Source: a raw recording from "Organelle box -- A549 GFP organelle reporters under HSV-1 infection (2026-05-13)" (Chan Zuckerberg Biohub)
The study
Live A549 human lung adenocarcinoma cells, each well carrying one of eight GFP-tagged organelle markers, are left uninfected or given mCherry-tagged herpes simplex virus 1 (HSV-1) at MOI 3 and filmed on a spinning-disk confocal.

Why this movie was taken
It is one of 15 infected fields with the VPS35 marker; 9 uninfected fields (well A4) are the control. Fields of one well may overlap and are not independent replicates. The field was not chosen for what it shows. Four panels of one field: top left, GFP-VPS35 (retromer / endosomes), maximum projection that may miss part of the cells' depth; top right, label-free phase, one plane; bottom left, the virus's mCherry, which fills infected cells, one plane; bottom right, Hoechst (DNA), one plane. Eight frames, at 0, 3, 6, 9, 12, 15, 18 and 21 h after virus was added; 0.352 µm per pixel. Cells can move, divide or detach unseen between frames. Contrast is fixed, with gamma 0.7 on fluorescence; the brightest parts can saturate. Bleaching, drift and focus are not corrected.

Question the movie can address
Over 21 h after virus is added, what happens, if anything, to the VPS35 signal, cell shape, viral mCherry and Hoechst-stained nuclei, and does it differ between cells?

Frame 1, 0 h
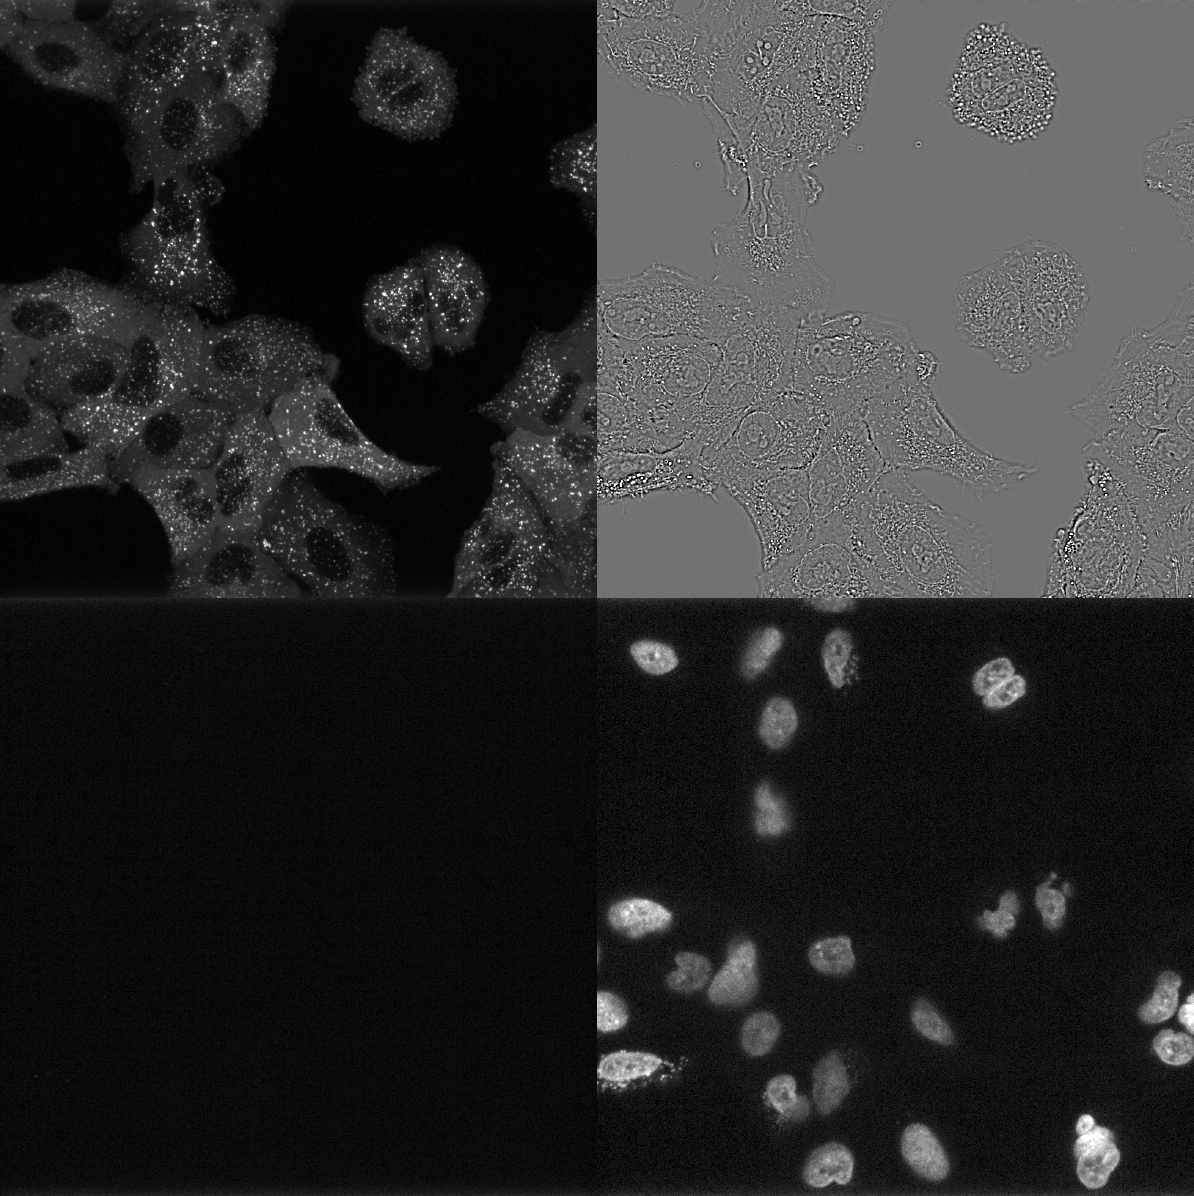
The system is A549 lung epithelial cells about to meet HSV-1, with endosomal sorting as the readout. VPS35 is the core of retromer, a complex that cycles between the cytosol and endosome membranes, where it retrieves receptors to the Golgi or the cell surface before they reach lysosomes. In other work, HSV-1 enters by membrane fusion, its capsids travel along microtubules to the nucleus, and new capsids later gain their envelopes from trans-Golgi or endosome-derived membranes. Infection could therefore redistribute retromer, either directly or through general cell collapse.

At 0 h the cells look uninfected. No cell fills with viral mCherry, as expected before the virus has expressed its genes. VPS35 forms many separate puncta over a diffuse cytosolic pool and is largely excluded from nuclei, consistent with normal exchange between membrane and cytosol. Most cells are spread in cohesive islands, while a close pair, possibly recent daughters, and a compact body with two adjoining nuclei, either one binucleate cell or two cells pressed together, sit apart.

The cells already differ: VPS35 levels and puncta density vary, some nuclei are lobed or fragmented-looking, and a few have Hoechst specks beside them, perhaps dye in lysosomes or DNA fragments. These features precede viral expression, so they cannot later be counted as its effects.

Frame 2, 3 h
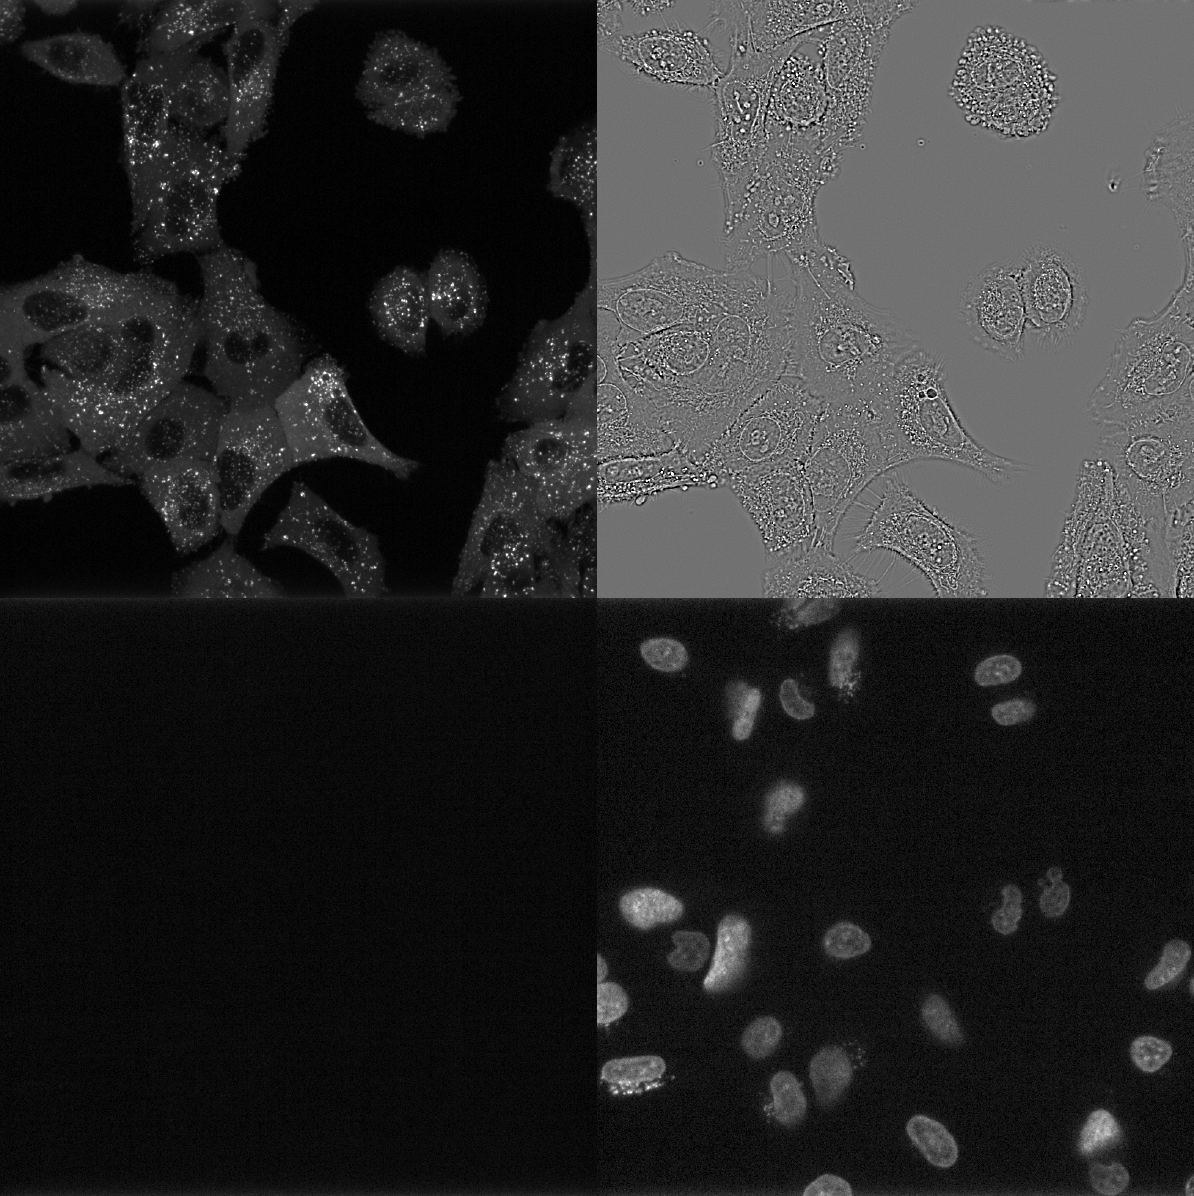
At 3 h the infection is still silent by its reporter: no cell shows viral mCherry above background. In other work, HSV-1 immediate-early transcription can begin within this window, so entry may have happened without enough reporter accumulating to detect. Retromer stays on endosomes in all the cells, since VPS35 keeps its puncta, cytosolic pool and nuclear exclusion. The isolated pair now has fewer, brighter puncta near the nuclei, perhaps endosomes clustering as these cells contract.

The clearest change is in cell spreading. The pair draws in, one island-edge cell becomes spindle-shaped, and another pulls away from its neighbours, trailing thin retraction fibres, while a central cell spreads further. The net effect is small: the cells cover about 47% of the field instead of 50%, whereas uninfected A549 fields spread slightly over these hours. Early infection or ordinary motility could explain that.

The compact body's two nuclei have moved apart, and a line of VPS35 puncta with a notch in the outline now lies between them, so these are probably two apposed cells, perhaps recent daughters. Both cells of the isolated pair survive with lobed or blebbed nuclei, arguing against rapid apoptosis. Hoechst is dimmer in many nuclei, but it also dims in uninfected cells, so this need not reflect infection.

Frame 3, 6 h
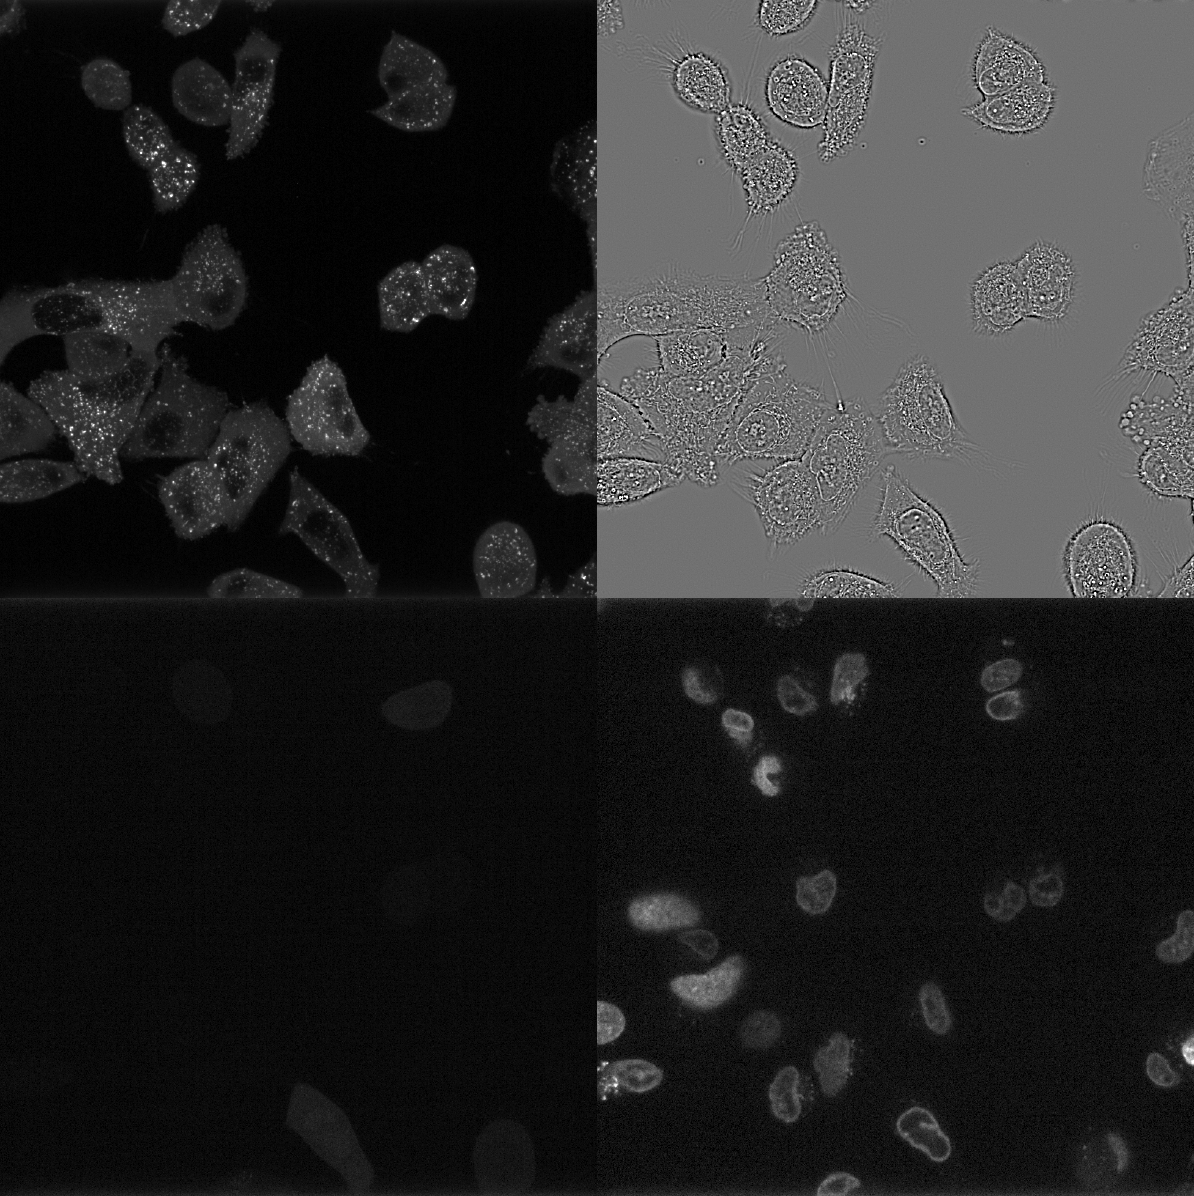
Infection becomes visible between 3 and 6 h, and the whole cell sheet contracts. Cell cover falls from about 47% to 30% of the field, while uninfected A549 cells keep spreading over the same hours, so this exceeds ordinary motility. The upper island breaks into rounded cells trailing retraction fibres, probably as adhesion and cytoskeleton weaken.

Several cells now make enough viral mCherry to rise faintly above background, including a spindle-shaped cell below the central island and two rounded cells. Others stay dark though they too have contracted, so viral expression is uneven, perhaps from differences in delivered genomes or timing; in other cells onset also spreads over more than 3 h (PMC5671993).

In the spindle-shaped cell, Hoechst shifts from an even fill to a nuclear rim, and the lower rounded cell has a crescent. In other work, growing HSV-1 replication compartments push host chromatin outward, from about 4 h in Vero cells (PMC6832731), the likely cause here. Rims in some mCherry-dark cells may mark infection below reporter detection, while two large nuclei in spread cells remain uniform.

Retromer stays on puncta in most cells, but the upper mCherry-positive rounded cell is largely diffuse; thickness confounds its apparent loss of nuclear exclusion. In the compact body, mCherry fills only one half, which shows two apposed cells.

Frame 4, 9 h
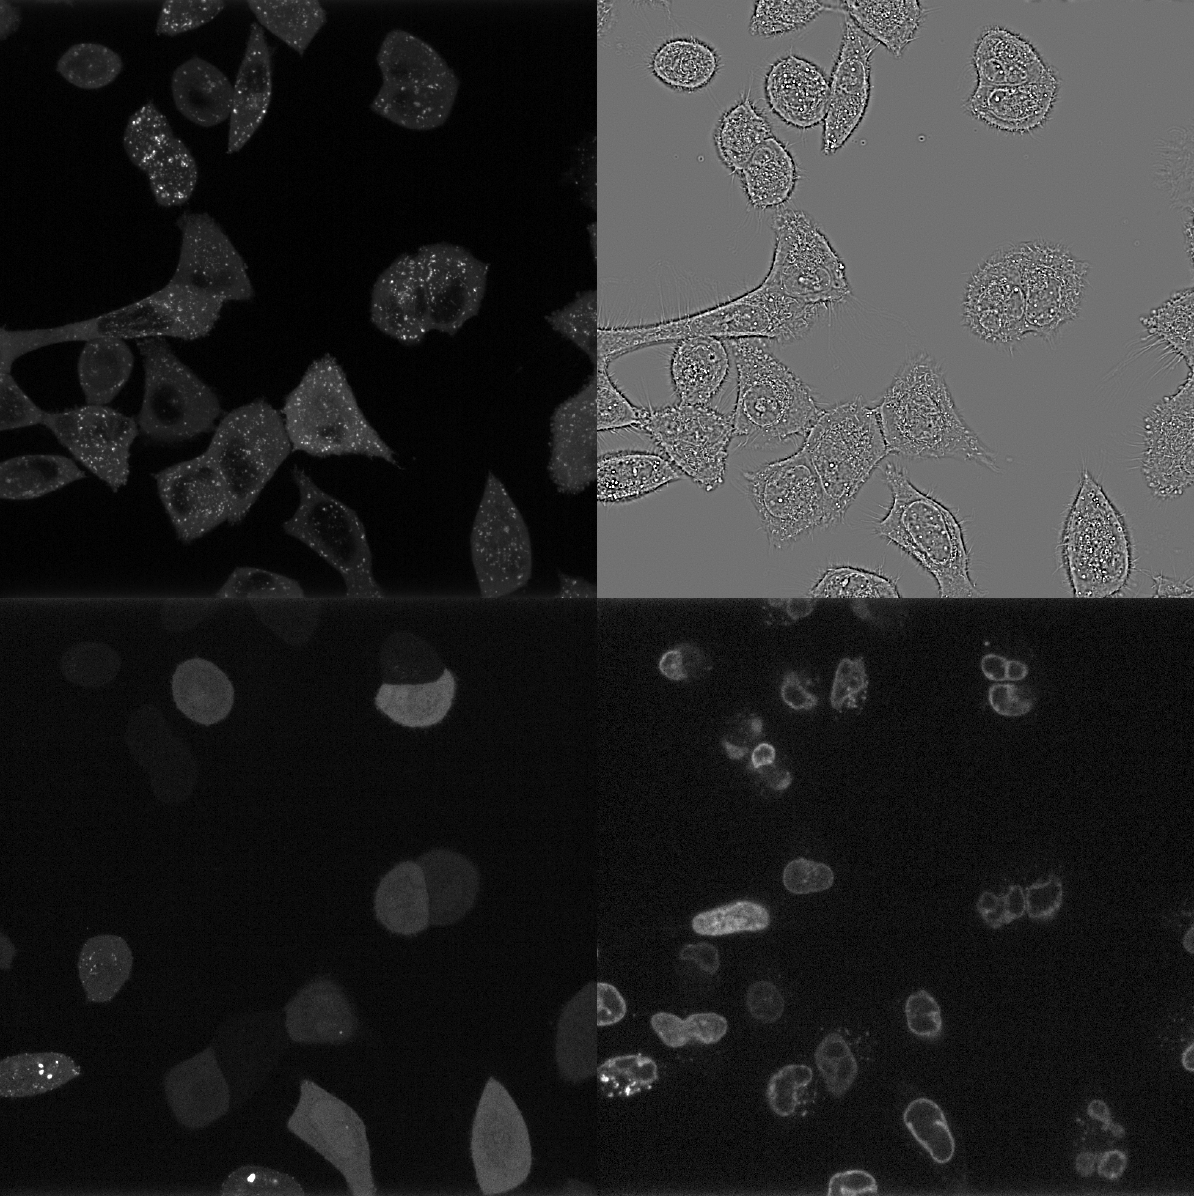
Viral gene expression accelerates and spreads between 6 and 9 h. The cells already expressing mCherry brighten about four- to tenfold, and many others now cross detection. Chromatin follows the same course: clear Hoechst rims go from about a fifth of scored nuclei to about two-thirds, while few uninfected nuclei show them. Several newcomers already had rims at 6 h, including the small rounding cell in the left island and one below the central island, supporting my guess that rims preceded detectable reporter. Two broad-nucleus cells in that left island stay dark with no clear rim, yet both narrow, one into a long band and the other with a pinched nucleus. Contraction therefore does not require detectable mCherry; pulling by neighbours or early infection could explain it.

Paired cells express at different levels across sharp borders, indicating separate cytoplasms without fusion. The lower rounded cell re-elongates while its DNA appears as several small bodies.

Retromer puncta persist in most cells, coarse in the moderately expressing pair but sparse in the brightest cell, so reporter level does not simply predict VPS35 dispersal. The upper rounded cell again shows a darker nucleus, suggesting its earlier loss of exclusion was a thickness effect. Bright mCherry granules in the left-edge cell, which also has Hoechst specks, may be lysosomal.

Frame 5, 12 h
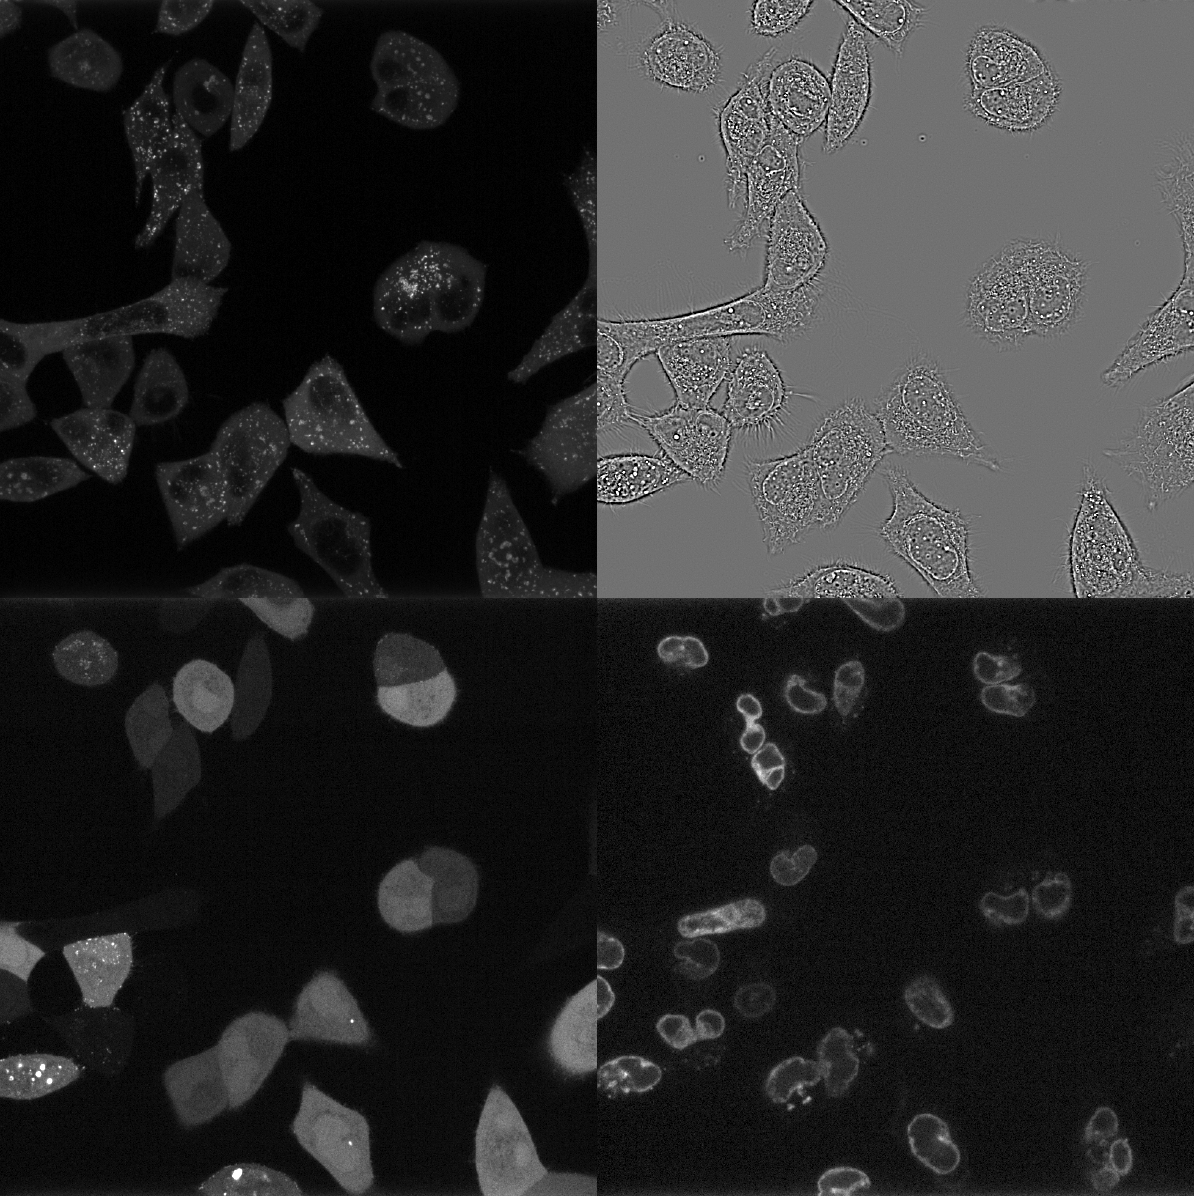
Viral expression keeps rising in most cells between 9 and 12 h, but at different rates. In the central pair, the initially dimmer cell overtakes its neighbour, so late onset does not fix final output. The long band-shaped cell only now faintly crosses detection, making early infection a stronger explanation for its contraction. Its neighbour with the pinched nucleus stays almost dark, yet its DNA now forms two rimmed bodies, perhaps a nucleus still joined out of plane.

Cell rounding proves reversible in some cells. The rounded upper-left pair and the small granular mCherry cell re-spread while expressing, whereas a dark neighbour rounds up, leaving retraction fibres. The recovery is local: cells still cover only about 29% of the field and the islands do not re-form, so contact loss lasts even where single cells flatten again.

Retromer stays on membranes, but its compartments change form. In the brighter half of the centre-right pair, VPS35 gathers beside the nucleus, and the upper round cell shows a smaller cluster. In the lower cell that re-elongated at 9 h, VPS35 outlines enlarged, partly ring-like bodies, perhaps swollen endosomes. Microtubule reorganisation could draw endosomes inward, but the triangular and upper-left cells keep scattered puncta, so clustering is not universal.

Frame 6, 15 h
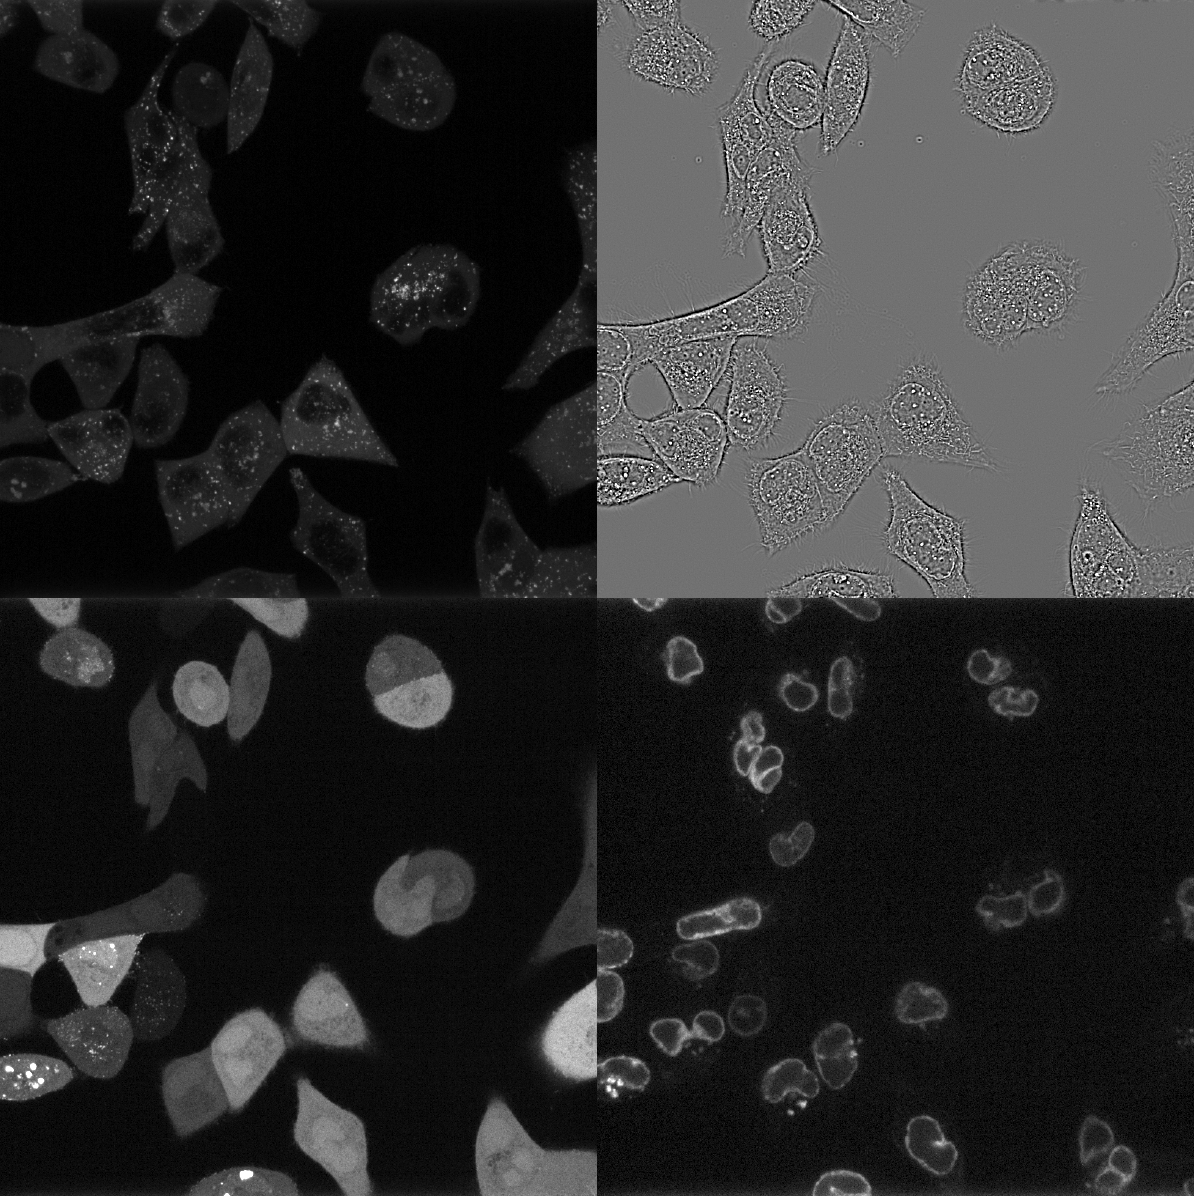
Infection reaches the late starters between 12 and 15 h, while early expressers slow down. The long band-shaped cell, the cell with two rimmed DNA bodies and a right-edge cell now express clear mCherry; the upper round cell and the spindle-shaped cell rise by only about a third, after roughly doubling or more in the previous interval. Reporter output in those early cells may be approaching balance between synthesis and loss. The dark cell that rounded at 12 h has re-spread and become faintly positive, so its rounding was also transient.

In the two newest expressers of the left island, mCherry granules stand out over weak diffuse signal. They could be lysosomes holding reporter, including material taken up from neighbours.

Retromer responses still diverge. VPS35 remains clustered beside the nucleus in the brighter centre-right cell, but the upper round cell's cluster shrinks to a small spot over a diffuse pool, so most of its gathered retromer did not stay there. The centre-right pair's boundary, already bent at 12 h, becomes deeply hooked yet stays sharp: the cells remodel their contact without mixing cytoplasm. The brighter patch inside the dimmer partner matches its Hoechst-rimmed nucleus, so it is nuclear mCherry, not a piece of its neighbour. Hoechst rims persist.

